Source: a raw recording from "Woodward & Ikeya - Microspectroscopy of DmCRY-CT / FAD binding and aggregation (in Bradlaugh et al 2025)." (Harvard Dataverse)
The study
The authors investigate the C-terminus of Drosophila cryptochrome (DmCRY-CT) in relation to magnetosensitivity. This part is in vitro work on the peptide with flavin adenine dinucleotide (FAD).

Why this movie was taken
To follow a cell-free solution of 100 µM DmCRY-CT and 10 µM FAD, pH 7.4, under a focused 450 nm laser (2.1 kW/cm2; file name: 5 mW, 100 ms exposure). Two greyscale panels show the same field at the same time. Left: fluorescence, emitter inferred to be flavin; the central disc is the laser-lit area, not a cell or droplet. Right: called bright-field by the authors, but inferred to be the same image about 8 times brighter (fluorescence plus weak transmitted light), to show the surroundings; the lit spot is saturated white. There are 182 frames, 1 min apart, from -2 to 179 min. The laser is inferred to be off in the first two frames and on from the third (0 min); whether it stayed on between frames is unknown, as are temperature and focal depth. Each panel is 56 x 47 µm, about 0.11 µm per pixel. Compressed 8-bit video, binned 2x2, stamps and scale bars cropped off; the brightest left-panel pixels are clipped. No control or replicate deposited.

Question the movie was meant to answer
What, if anything, changes in the solution over time, inside and around the lit area?

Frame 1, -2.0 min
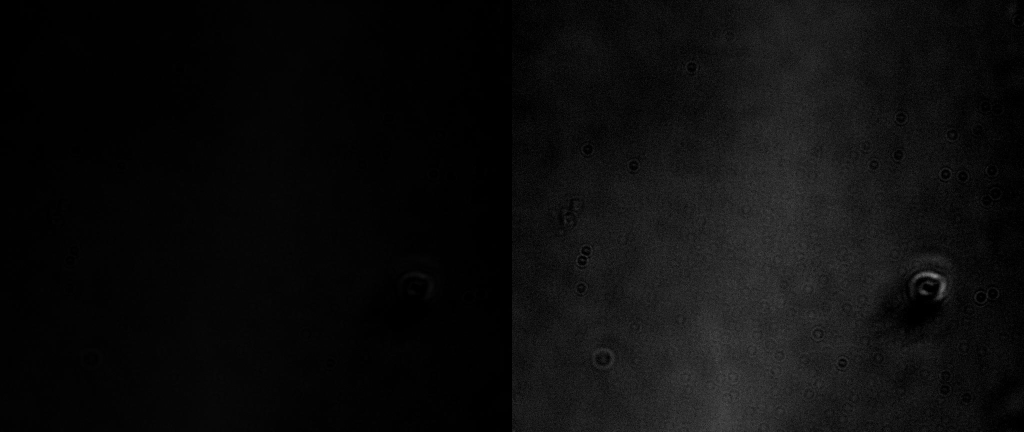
This is a cell-free solution in which the C-terminal peptide of fly cryptochrome outnumbers FAD ten to one. In full-length cryptochrome, FAD sits in a pocket of the photolyase-like domain, where blue light drives electron transfer along a tryptophan chain to the flavin and loosens the C-terminal tail. The peptide lacks that pocket, yet in earlier fly work the C-terminus alone supported magnetic responses, so how it would engage a flavin is an open question. Free FAD also absorbs at 450 nm. It fluoresces weakly because its adenine stacks on and quenches the isoalloxazine ring, and its triplet state can take electrons from adenine or from oxidisable residues, forming radicals and, with oxygen, reactive species. The experiment asks whether intense local excitation merely bleaches flavin or also changes the peptide, for example by crosslinking, aggregation or condensation.

For now the flavin is unexcited: the fluorescence panel is nearly black, and its faint structure matches the transmitted-light pattern. The solution where the laser will probably land shows no distinct droplets or network, only faint out-of-focus rings. Micrometre-scale ringed particles and one larger shadowed body already exist before illumination. They could be peptide aggregates, dust or marks on the glass, so they cannot later be counted as light-induced.

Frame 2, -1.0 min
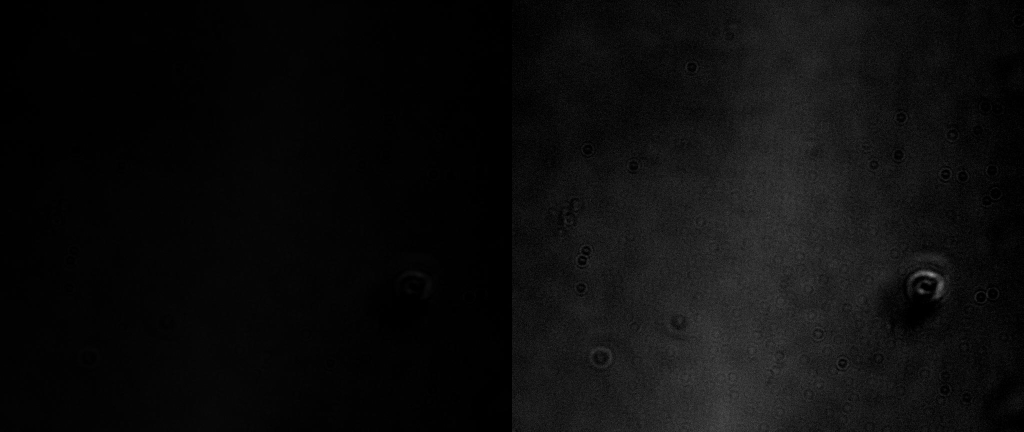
The solution is still in the dark, and its flavin remains unexcited: the fluorescence panel stays nearly black, with no sign of a reaction. The suspended material is not static, however. A blurred ringed particle has appeared in the lower part of the field, left of the centre. A free micrometre-sized particle in water can wander several micrometres in a minute, so the newcomer probably drifted in rather than formed here.

The large shadowed body and the large ringed particle on the opposite side shift together by about 0.3 µm, whereas the sharp dark-centred particles and most of the faint rings keep their places exactly. This suggests two populations: objects carried by the sample, which moves slightly as a whole, and marks that probably lie on the optics rather than in the solution.

This refines the earlier reading: the shadowed body and the large ring report how the sample moves, while the sharp marks cannot. Particles can also appear without the laser, so a single new one after illumination would not show light-driven assembly.

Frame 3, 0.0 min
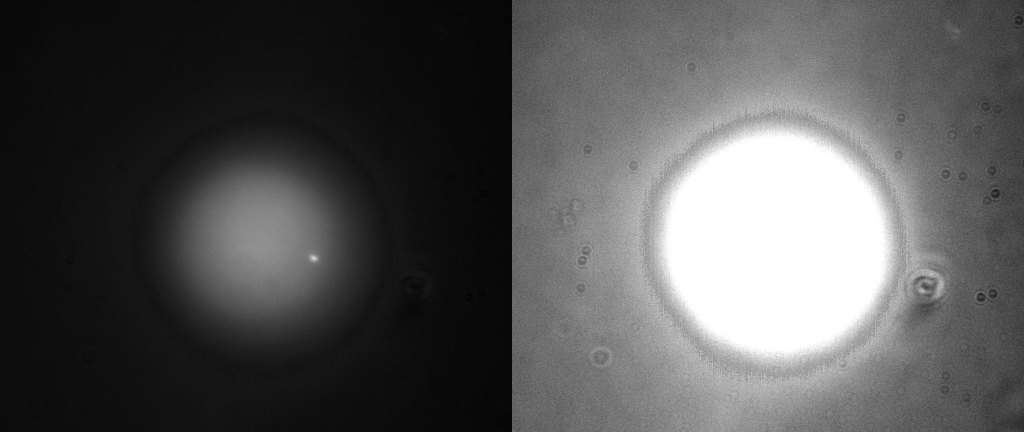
The laser is now on, and flavin in the lit solution fluoresces, turning the nearly black field into a broad glow that fades smoothly outward, probably following the beam profile. At this intensity, each free FAD would be excited roughly 10⁵ times per second. Radical chemistry could therefore start within the exposure, although this single frame cannot show it. Free FAD should also diffuse across the spot in well under a second, bringing in fresh flavin.

One sharp spot, about 1 µm or smaller, outshines the disc below and to one side of its centre. No distinct particle was there a minute earlier. It may be a flavin-rich peptide aggregate formed by the light, but a drifting particle that binds flavin or scatters light fits equally well.

The sharp particles and shadowed body outside hold their places. The saturated transmitted-light panel hides the lit interior, and the dark rim is probably optical or a compression effect, not evidence of depleted flavin.

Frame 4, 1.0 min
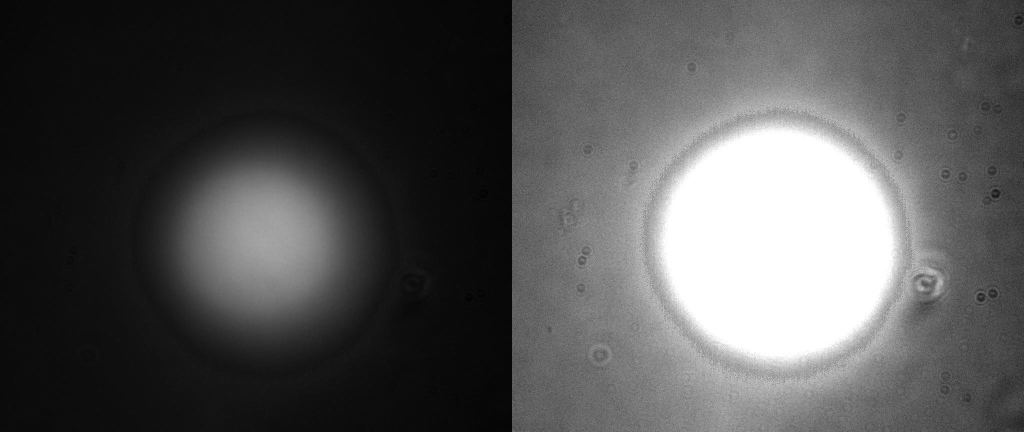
The lit flavin has not visibly bleached after a minute; its glow is modestly brighter, by about 14% at the centre, with much the same smooth profile. Fresh FAD diffusing in could offset local loss, but resupply alone should not push the signal above its starting level. Some FAD may have become more fluorescent, through unstacking of its adenine on contact with peptide or conversion to brighter products such as FMN-like flavins. A small change in laser power, or an incomplete first exposure, would explain a one-frame rise equally well.

The sharp bright spot has gone, and no other has replaced it. It therefore did not seed a stable, growing aggregate where it appeared. It most likely drifted away or out of focus, although bleaching or dissolving is possible, and this weakens the case for light-driven assembly at the first exposure.

Outside, the shadowed body and the large ringed particle shift together by about 0.25 µm, as they would if the whole sample moved, and no material gathers around the beam. The sharp marks stay put, but they did so in the dark too and cannot report flow in the liquid.

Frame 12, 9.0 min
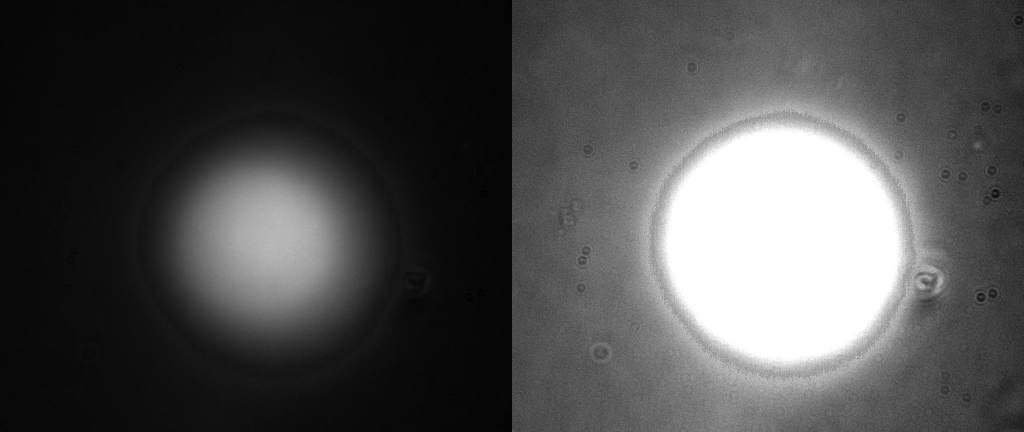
The lit solution is still gaining fluorescence rather than bleaching. The flavin glow climbs about 11% at its centre through these eight minutes, mostly in the first four, and keeps a smooth profile. An incomplete first exposure cannot account for this continued rise, but slow laser drift still could. The surroundings dim by about a sixth meanwhile, which argues against a shared gain change. If the exposure is unchanged, lamp fading cannot explain the loss, because the light seen there before the laser came on was smaller than the drop. Laser-excited stray light or out-of-focus flavin emission has therefore probably fallen.

If the rise is chemical, fluorescent material must build up faster than it bleaches or diffuses away. Small photoproducts should leave the spot within seconds, so a minutes-long rise would fit better with flavin or its products held on peptide, crosslinked peptide or the glass, or with products spreading through the wider solution. None of these is resolved here.

No lasting aggregate is visible. A faint speck near the disc's edge at 5 min is gone a minute later, and outside, drifting particles come and go while the shadowed body and the large ring wander slightly together. The glow has shifted about 0.5 µm toward the shadowed body, probably through beam drift.

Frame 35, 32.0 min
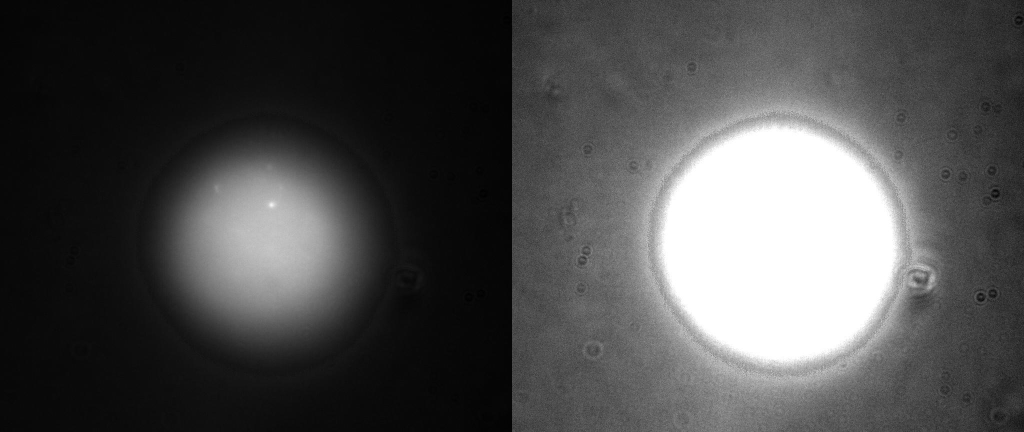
The lit solution now seems to be producing or collecting small flavin-bright particles. Faint specks appear from about 16 min, a few at a time in changing places. By 28 min two are clearer, at 31 min about seven show at once, and at 32 min one is clearly brighter than any before, with fainter ones toward the disc's edge. Each set is at new positions a minute later. The brightest specks at 28 and 32 min lie within about 0.3 µm of each other, but no speck sits there in the minutes between, so this is a coincidence of passing particles rather than one that lodged and grew.

Recurrence and rising number strengthen the case for aggregation, perhaps of photo-oxidised or crosslinked peptide holding flavin, but drifting particles that pick up flavin still fit. The smooth glow rises only slightly, by about 7% at its centre, so most of the emission remains diffuse.

Outside, the shadowed body and the large faint ring drift together by about 0.9 µm while the sharp marks stay fixed. The sample is therefore moving slowly as a whole, past marks on the optics.

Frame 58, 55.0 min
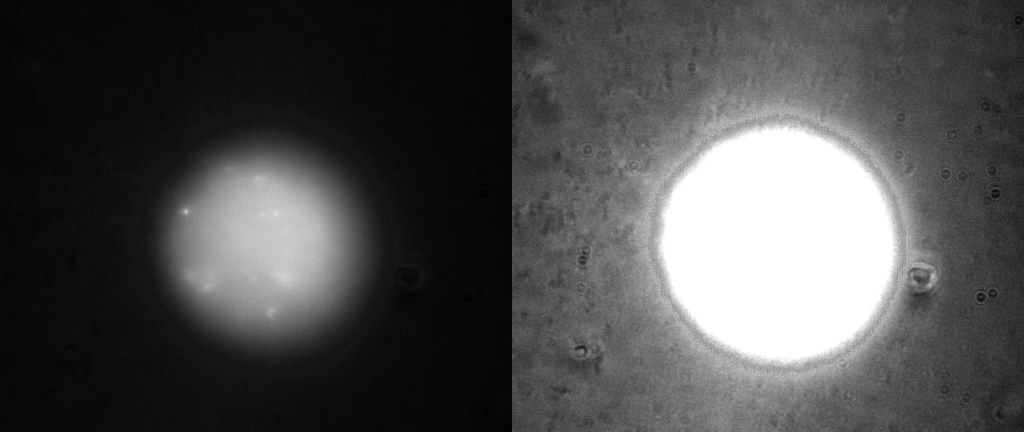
The lit solution is now accumulating aggregates that persist, not just passing specks. A flavin-bright particle at the disc's edge, on the side away from the shadowed body, holds its place from 33 min on, fading and brightening, and a second site higher in the disc joins it from 36 min. Hazy patches lower in the disc, faint at first from about 37 min, become brighter, irregular clusters by 55 min, and another site near the lower rim stays from 52 min. Lodging on glass and further capture of peptide and flavin would explain this. Traffic is heavy too: the bright speck of 32 min is gone by 33, and several bright bodies, notably at 45 and 46 min, cross the disc and leave within a minute or two, so arrival from the liquid is common and lodging is rare.

Outside the beam, dark grains appear near its upper rim by about 38 min and become dense by 55 min, mostly away from the shadowed body. The glow's shoulder brightens on every side, by about 15%, and most on the grainy side, while the centre gains only 3%. Diffusing photoproducts may be promoting aggregation beyond the light, or aggregates may be drifting outward. Spontaneous aggregation, settling or a focus change could also contribute, and without a dark control light dependence is unproven.

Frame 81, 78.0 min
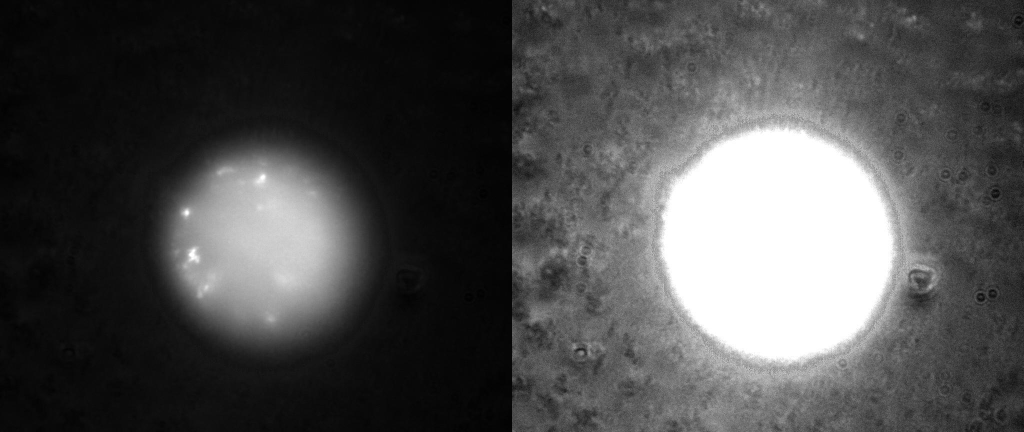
The solution's aggregates are now coarsening into clumps, both in the light and well beyond it. In the beam, the edge particle away from the shadowed body keeps its place and roughly doubles in brightness between about 60 and 74 min, while small neighbours along that rim gather into a chain. At 76 min a branched, very bright cluster appears just inward of this chain, whose older specks remain beside it. The sample barely moves at that moment, so neither drift nor molecule-by-molecule growth explains so abrupt an arrival; a preformed aggregate probably drifted in and lodged. Others only visit: a bright cluster on the shadowed body's side at 75 min is gone a minute later. The upper site stays steady until 77 min and is then overlain by a bright elongated clump at 78 min, which may be another visitor rather than growth in place.

Outside, the grains become coarse dark and bright clumps, still densest on the same side but now reaching other parts of the field. The matching asymmetry fits exchange between the two regions. Spread this far could reflect diffusing photoproducts, but also spontaneous aggregation. The diffuse flavin glow gains only about 3% at its centre, so the new brightness is mostly in the aggregates and toward the rim.

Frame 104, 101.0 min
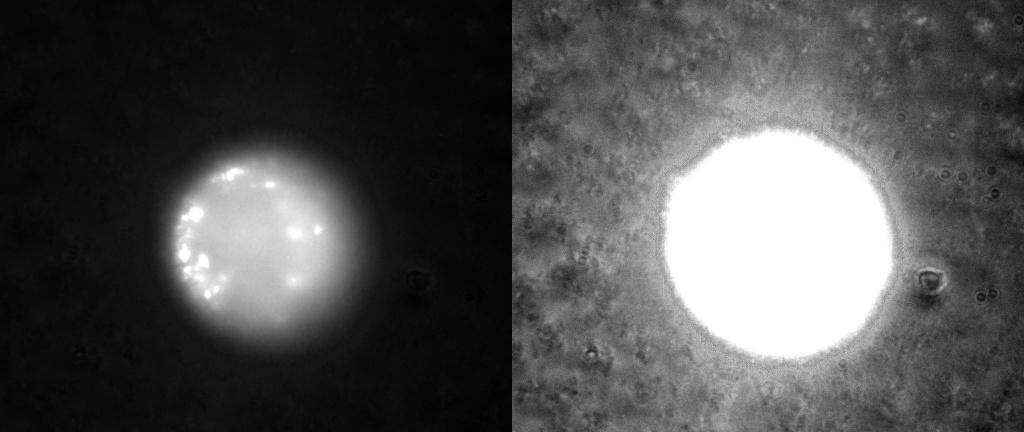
The aggregates are now crowding the beam's rim on the side away from the shadowed body, and sample movement explains part of it. Over this interval, mostly after 88 min, the rim clumps, the deposits inside the beam, the shadowed body and a ringed particle on the far side all shift together by about 1 µm, while the lit disc stays nearly in place. The aggregates are therefore probably held on glass or in a network that moves as a whole. The drift carries that rim's densely clumped material into the light, where its flavin is excited. The glow's outer skirt also tightens on every side between 93 and 97 min, so focus or beam width changed as well. The abrupt filling-in at that time is therefore not pure growth, and rim brightening alone is weak evidence of further capture.

Drift cannot explain the deposits that appear well inside the beam, one by 82 min and another beside it by 90 min, and then persist and move with the rest. They more likely settled or lodged from solution, or grew there. The diffuse glow changes little at its centre, so free flavin is not visibly exhausted.

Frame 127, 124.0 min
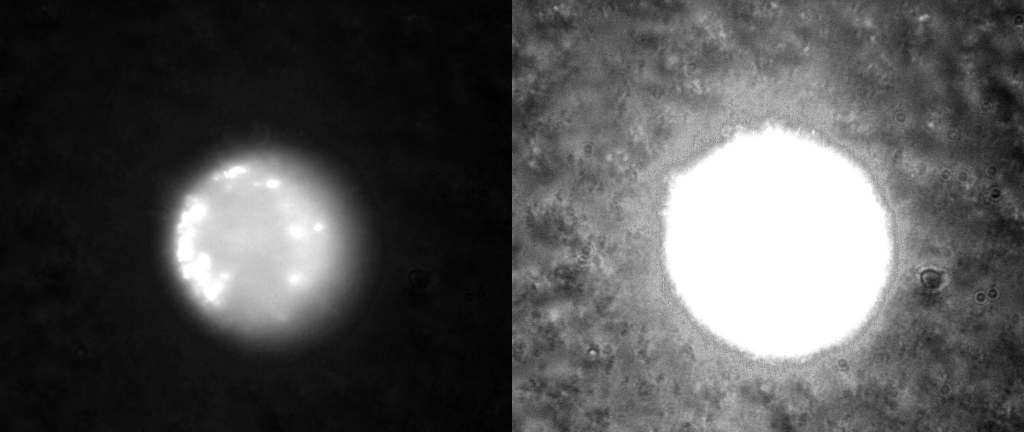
The aggregates in the light are now mostly staying where they lodged, with few new ones arriving. The deposits inside the beam keep the same arrangement, and no lasting new one appears there, so the build-up has probably slowed in this plane. A surface-attached layer or a loosely connected network would hold them this way.

The most striking change is in the rim clumps on the side away from the shadowed body. They brighten from 109 to 112 min until they almost merge, fall back to separate specks at 116 min, then merge again by 120 min. Aggregates are unlikely to form, dissolve and re-form so quickly. By 116 min the shadowed body and a far-side ringed particle slip back about 0.6 µm, taking rim material out of the light, and the glow's skirt broadens on all sides; both reverse by 120 min. Sample position and focus therefore change together and set how strongly the rim's flavin is excited. Clipping exaggerates the merging. At matched sample positions the rim is still about 5% brighter than ten to fifteen minutes earlier, so slow real accumulation may underlie the flicker.

Outside, clumping now spreads strongly to the shadowed body's side, and the surroundings brighten by about 9%, as they would if the clumps scattered laser light or carried excited flavin. The diffuse glow in the centre remains nearly steady.

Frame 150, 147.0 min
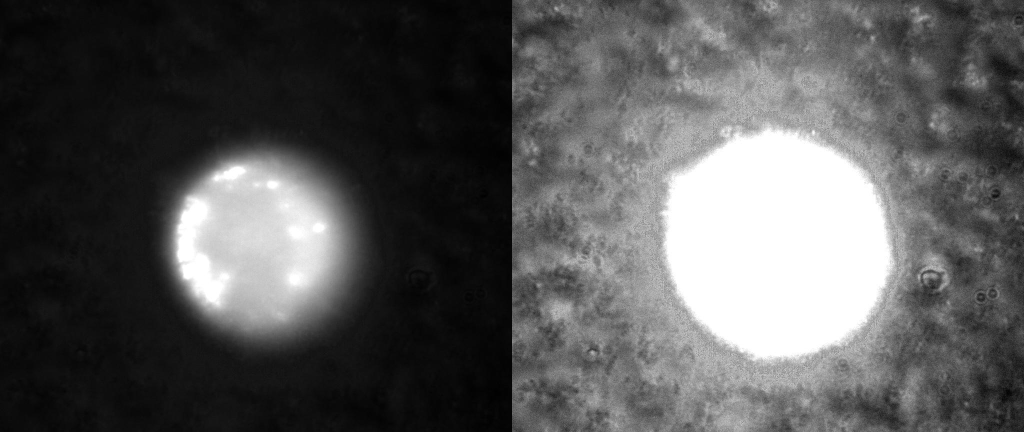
The aggregates inside the beam are close to a standstill, while loose material outside keeps moving. The deposits in the beam keep their arrangement throughout, and at most a faint speck or two joins the upper group. The clumps on the rim away from the shadowed body stay nearly merged. The shadowed body also barely moves, so steady rim brightness while the sample is still supports the view that the earlier flickering came from position and focus.

Outside, clumps on the shadowed body's side become nearly as dense as those opposite, largely erasing the earlier one-sided pattern. One persists far above that body from 128 min, whereas another, nearer the beam on that side at 136 to 139 min, is gone by 143 min; a grainy patch appears elsewhere by 147 min. Mobile clumps moving through the focal plane, some of them lodging, fit this better than new aggregation at each site. Bright grains also persist just beyond the beam's upper rim, and the surroundings go on brightening slowly.

The diffuse flavin glow is nearly unchanged in the centre, so resupply or bright photoproducts probably still balance bleaching.

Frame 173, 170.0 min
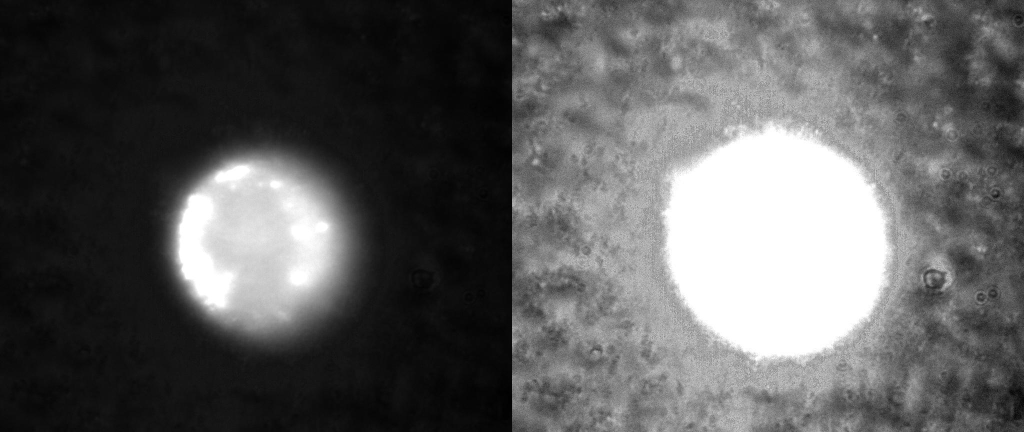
The aggregates now look largely arrested both outside and inside the beam. Many clumps beyond the light keep their arrangement for the whole 23 min, as do the grains at the upper rim, so the loose movement noted earlier has largely subsided here. A settled layer or a gel-like network would behave this way. Fine grains above and to the rim-clump side of the beam soften, which could be clearance or coalescence, but glare or a slight focus change is simpler. The surroundings brighten by about 13%, too much for the weak transmitted light alone, so clumps outside probably scatter laser light or hold excited flavin.

In the beam, the rim clumps first dim at 149 to 150 min as the sample slips back, then merge into a broad band by 153 to 155 min as the shadowed body and a far-side ringed particle shift outward on the body's side by 0.4 to 0.6 µm. The glow's skirt tightens on every side in the same minutes, so refocusing accompanies the drift. Refocusing would explain why the deposits nearer the shadowed body brighten at once although drift takes them toward the dimmer edge. Their slower gain afterwards, with haze joining them, leaves room for continued capture of flavin or peptide. The diffuse flavin glow still shows no net bleaching.

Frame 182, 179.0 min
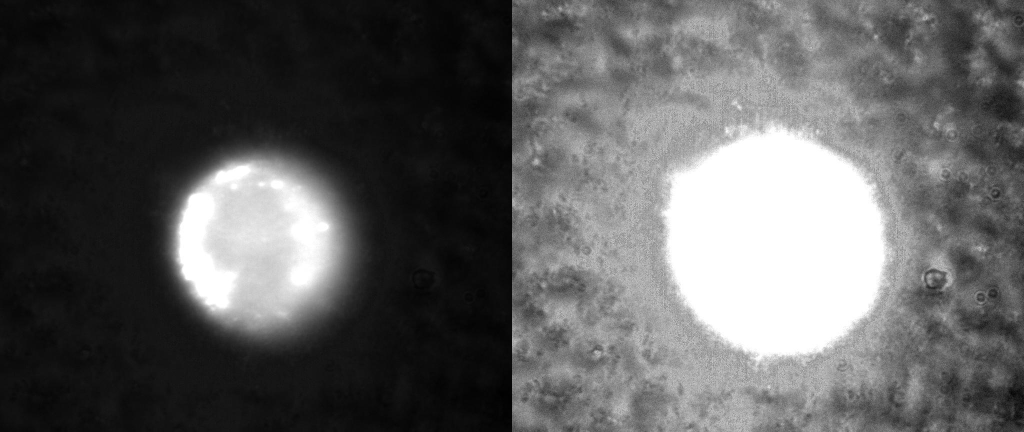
The aggregates end the recording essentially arrested, with only slow filling-in inside the light. Clumps outside keep their places, as a settled layer or gel-like network would. In the beam, flavin-bright haze further joins the deposits nearer the shadowed body, and the rim band reaches closer to the upper clumps. The shadowed body shifts by only about 0.1 µm, so drift explains little of this. Continued capture of peptide or flavin could do it, but the glow's outer skirt draws in on every side, most on the shadowed body's side, so a small focus or beam change may contribute. The diffuse flavin glow in the centre is nearly unchanged.

Over three hours, then, the solution went from no distinct aggregates to persistent flavin-bright deposits without visible net bleaching. Photo-oxidised or crosslinked peptide holding flavin is a plausible explanation. However, clumps also formed or settled far outside the beam, and without dark, FAD-only or peptide-only controls, neither light dependence nor their composition is established.

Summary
DmCRY-CT peptide and FAD were mixed without cells, so any change must come from photochemistry, aggregation and transport. Excited flavin can form radicals and reactive oxygen that oxidise or crosslink peptide; this chemistry is known elsewhere but not visible here. In a fungal flavin photoreceptor, singlet oxygen from its own flavin oxidised the protein, which formed amorphous aggregates, in the dark as well (PMC6054393). Before illumination (-2 to -1 min) the solution held scattered particles but no dense clumps. From 0 min the flavin fluoresced as a smooth glow. Its centre rose about a quarter by 9 min and then ever more slowly, to about 60% above the start, while its shoulders roughly doubled; no net bleaching was visible. Transient specks recurred from about 16 min, and from 33 to 36 min some flavin-bright particles persisted. Dark grains emerged beyond the beam from about 38 min and became coarse clumps by 78 min, first on one side and on both by 124 min. Deposits then built up at the beam's rim, partly because the sample drifted and refocused, and well inside it from about 80 min. New arrivals in the light slowed by 124 min, while the surroundings began to brighten. By 179 min the clumps were nearly arrested, as in a settled layer or gel-like network, with haze still slowly joining the lit deposits.

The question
The movie answers the question partly. It clearly shows that the solution changes: persistent flavin-bright deposits accumulate inside the lit area, and clumps appear around it. The 1 min frame shows a smooth glow and few particles; 55 min shows lit specks and outside grains; 124 and 179 min show coarse clumps outside and crowded deposits inside. It does not show why. Clumping reaches far beyond the beam, so diffusing photoproducts, spontaneous aggregation and settling all remain possible. Sample drift and focus changes, which occur together, cause much of the rim's minute-to-minute brightening. Without dark, FAD-only and peptide-only controls or a replicate, neither light dependence nor composition is established.

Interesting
1. By 179 min the lit deposits form an incomplete ring around a smoother centre. Intermediate light may favour aggregation or sticking, while intense light bleaches, heats or disperses material. Confidence in the pattern is moderate, because drift and refocusing fed one rim; confidence in the cause is low. Vary power and beam width, and track fixed beads.

2. At 124 and 179 min, a smoother zone separates the beam from the coarse clumps in many directions. Aggregates could be depleted by capture at the spot or driven away by heating. Confidence is low, because glare could hide clumps. Image transmitted light with the laser briefly off, and measure temperature.

3. The central glow persists for three hours while its profile flattens: its shoulders rise on all sides and its outer edge tightens. A tighter focus could sharpen the edge but would not by itself raise the total light, which grew by at least half after 1 min, deposits included. Resupply, bright photoproducts or a flavin-holding film in the focal plane could, as could rising laser power. Confidence is high for persistence, low for mechanism. Compare FAD alone, monitor power and focus, and measure lifetimes, spectra and recovery after bleaching; chromatography could identify products.

